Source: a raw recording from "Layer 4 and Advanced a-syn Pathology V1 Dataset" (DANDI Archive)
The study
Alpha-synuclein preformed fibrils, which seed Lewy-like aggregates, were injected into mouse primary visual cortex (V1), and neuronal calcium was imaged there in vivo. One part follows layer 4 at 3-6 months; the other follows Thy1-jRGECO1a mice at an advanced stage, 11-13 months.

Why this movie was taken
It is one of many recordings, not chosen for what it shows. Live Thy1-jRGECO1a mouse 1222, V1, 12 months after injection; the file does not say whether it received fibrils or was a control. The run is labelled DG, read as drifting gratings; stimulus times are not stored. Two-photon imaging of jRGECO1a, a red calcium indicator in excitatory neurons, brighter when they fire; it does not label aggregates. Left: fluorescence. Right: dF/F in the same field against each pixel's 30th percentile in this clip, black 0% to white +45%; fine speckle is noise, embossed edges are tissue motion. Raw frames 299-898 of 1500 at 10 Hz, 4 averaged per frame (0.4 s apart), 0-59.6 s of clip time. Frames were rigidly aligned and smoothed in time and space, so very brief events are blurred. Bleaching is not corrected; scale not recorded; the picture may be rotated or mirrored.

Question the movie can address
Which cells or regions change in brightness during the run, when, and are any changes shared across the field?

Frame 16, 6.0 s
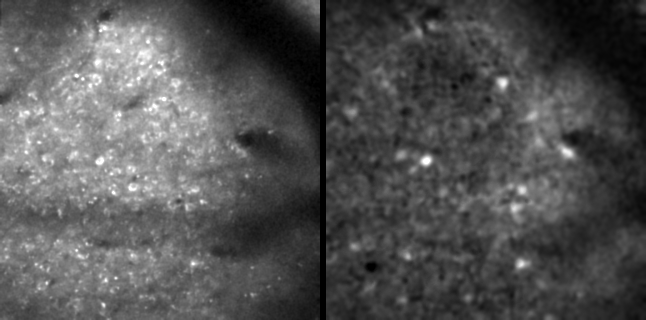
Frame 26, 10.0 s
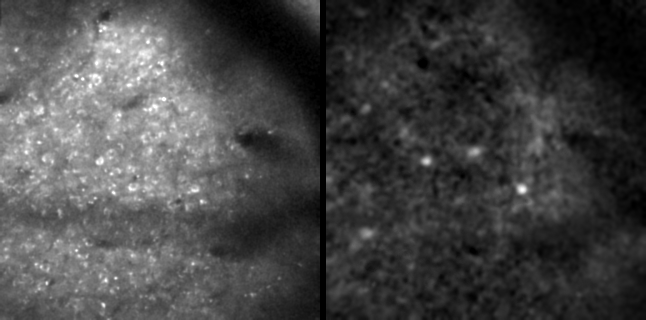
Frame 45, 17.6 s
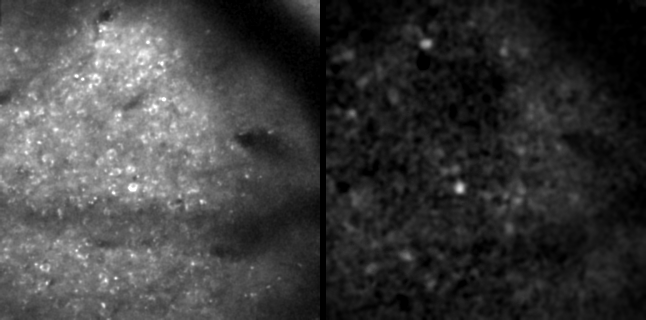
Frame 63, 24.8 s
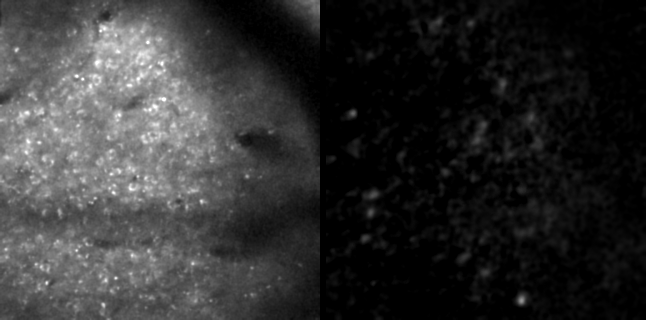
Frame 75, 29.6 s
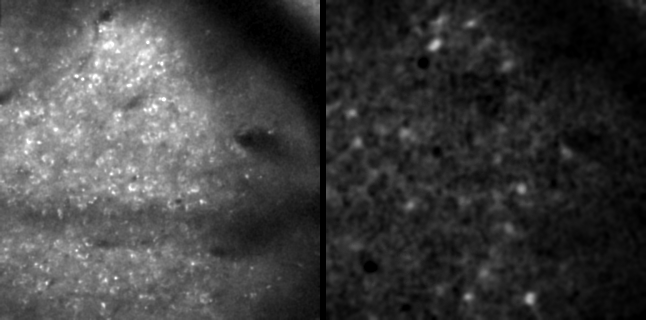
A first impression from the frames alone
Two distant neurons fire together again and again. Seen: the far-left cell is bright with the upper soma at 4.8, 11.6, 23.6, 35.6, 40.8 and 44.0 s, in events of very different size and background. The earlier notes found it to be the upper soma's best match among over 100 active cells. At 48.4 s a different far-left cell switches on while both partners are silent, so the pairing is not simply a regional brightness change. Established: V1 neurons with the same tuning, or with shared or recurrent input, can be co-active far apart. Inference: the two belong to one ensemble. Choosing the best of many pairs inflates the apparent match, so it needs a held-out test.

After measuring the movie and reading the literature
Two separated neurons share the same strong cycles
Two nerve cells about a quarter of the image apart in one mouse's visual cortex brightened together far more often than chance, in 10 of 11 clear events of one of them, and shared liking for the same moving pattern is a likely but untested reason.

The cause of this pairing could not be tested: stimulus identities, behaviour and the other 900 raw frames are not available. The pairing itself is real in this minute. An upper soma and a far-left soma, 84-85 pixels apart (a quarter of the field), correlate at r = 0.56 in neuropil-corrected fluorescence and 0.67 in dF/F, where shared clipping at zero may inflate it. Ten of 11 clear left-cell events have an upper-cell partner (p = 0.015), but a looser threshold gives 11 of 14 (p = 0.07), and 6 of 16 upper-cell events stand alone.

The reader's worry about picking the best pair was sound: some top matches from one half of the movie vanish in the other. This pair holds in both halves and beats nulls that allow for choosing among over 100 partners (p = 0.001-0.008). It is first-ranked in dF/F but second or third in fluorescence. Motion and neuropil do not explain it, and spatial smoothing cannot link cells so far apart.

What was missing is rhythm. A 4.0-s period is the strongest for both cells and for the population in four of six movies, from three mice; it is second and sixth in the other two. The run is labelled drifting gratings, so I infer a four-second stimulus cycle. Shared timing alone fails: whole-cycle shifts drop r to 0.27 or less. The cells agree on which cycles are strong, sharing 4 of their top 5 of 15 at most cuts, with cycle-peak r of 0.54-0.88 depending on the cut. Similar grating preference is the simplest account, about 60%. Against it, two of the biggest joint events fall in consecutive cycles, no repeat of the sequence was found, and support from other cells is weak and post hoc. Recurrent coupling or a shared state stays open: r is 0.32/0.55 after removing population components that exclude the co-active cells, but 0.15/0.41 when they are included. So 'one ensemble' is compatible with the movie, not shown by it.

Separated, strongly correlated pairs exceed shuffle in all five other movies, of which I trust three. This is expected: ensembles in mouse V1 are described in the nearest paper, PMC8376248, and tuning similarity does not depend on distance (PMC4040453). What remains is one more example. The mouse's treatment is unknown, so nothing here concerns alpha-synuclein.

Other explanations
Recurrent ensemble or shared variability beyond tuning (about 25%): correlation survives removing the cycle mean and group-excluded population components, and several cells join at 36 and 40.4 s. Nothing separates it from common tuning. The wider group was found by searching for matches to this pair and has no test of its own.

Arousal or locomotion gain (about 11%; may co-exist): consecutive strong cycles fit. Against: removing the population mean leaves r = 0.56/0.67. Mixed: other cells' mean is above average in 3 of the left cell's 5 strongest cycles and below in 2. Behaviour is not recorded.

Artefact of neuropil, motion, focus or display (about 2%): r hardly changes with neuropil coefficient; the 14 nearest ROIs (7 per soma) follow the far partner at only -0.41 to 0.28; shifts are sub-pixel. Display clipping affects the size of r, not its presence.

Chance through selecting a pair (about 2%): best-partner-corrected p = 0.001-0.008. Against my reading: several other top training partners failed in the held-out half, and one event test gave p = 0.07.

Screen light: dim corners also carry mild 4-s power (1.7-2.1 times neighbours, about 1.8% total fluctuation), so some leak or out-of-focus signal is possible, but the left cell's events reach about 0.5 dF/F and are soma-sized.

Alpha-synuclein effect: untestable; injection not stated.

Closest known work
Nearest: PMC8376248 (opened, passages): coactive pairs and ensembles in mouse V1, spontaneous and during gratings, tested by 1,000 circular shifts. Same kind of result and test; differs in GCaMP, awake mice, multiplane imaging over weeks and one grating direction. Left as new: only one more example, in a red indicator in an aged mouse of unknown treatment.

PMC13012721 (opened, passages): during gratings, signal correlation is the strongest of the measured factors in noise correlation and distance explains only 2-3%. Differs in scale and having stimulus labels.

PMC4040453 (opened, passages): mouse V1; signal correlation and preferred-direction difference show no dependence on distance, noise correlation does fall with it. Makes a separated, similarly tuned pair ordinary.

PMC4338011 (opened, passages): mean spontaneous pairwise r 0.02-0.03, weak decline with distance; a single pair at 0.56 is in the tail, but indicator and smoothing differ.

PMC10054929 (opened, passages): like-to-like wiring; a possible substrate, not measured here.

PMC8643497 (opened, passages): PFF-seeded mice, S1; pairwise correlations raised during whisking, not when stationary. Differs in area, injection site and known groups.

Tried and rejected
Neuropil: coefficient sweep leaves r 0.55-0.59. Motion: no correlation with shifts. Chance selection: rejected by corrected nulls and halves. Shared 4-s timing alone: whole-cycle shifts give -0.08 to 0.27 against 0.56/0.67. Driven only by three big events: r stays 0.41/0.37 without them. 

Could the processing have made it? Spatial smoothing (0.8 and 2 px) cannot join somata 84 px apart. Averaging 4 raw frames plus 1-2-1 smoothing blurs about 1 s, so sub-0.4-s order is unknown and fewer samples are independent; the shift and cycle-shuffle nulls use equally smoothed traces. The dF/F zero clip may raise 0.67, but 0.56 comes from the other panel. The excerpt (600 of 1500 frames) could be an unusually favourable minute; this is not tested.

Could not be done: held-out raw frames; the same cells in another recording; assigning grating direction.

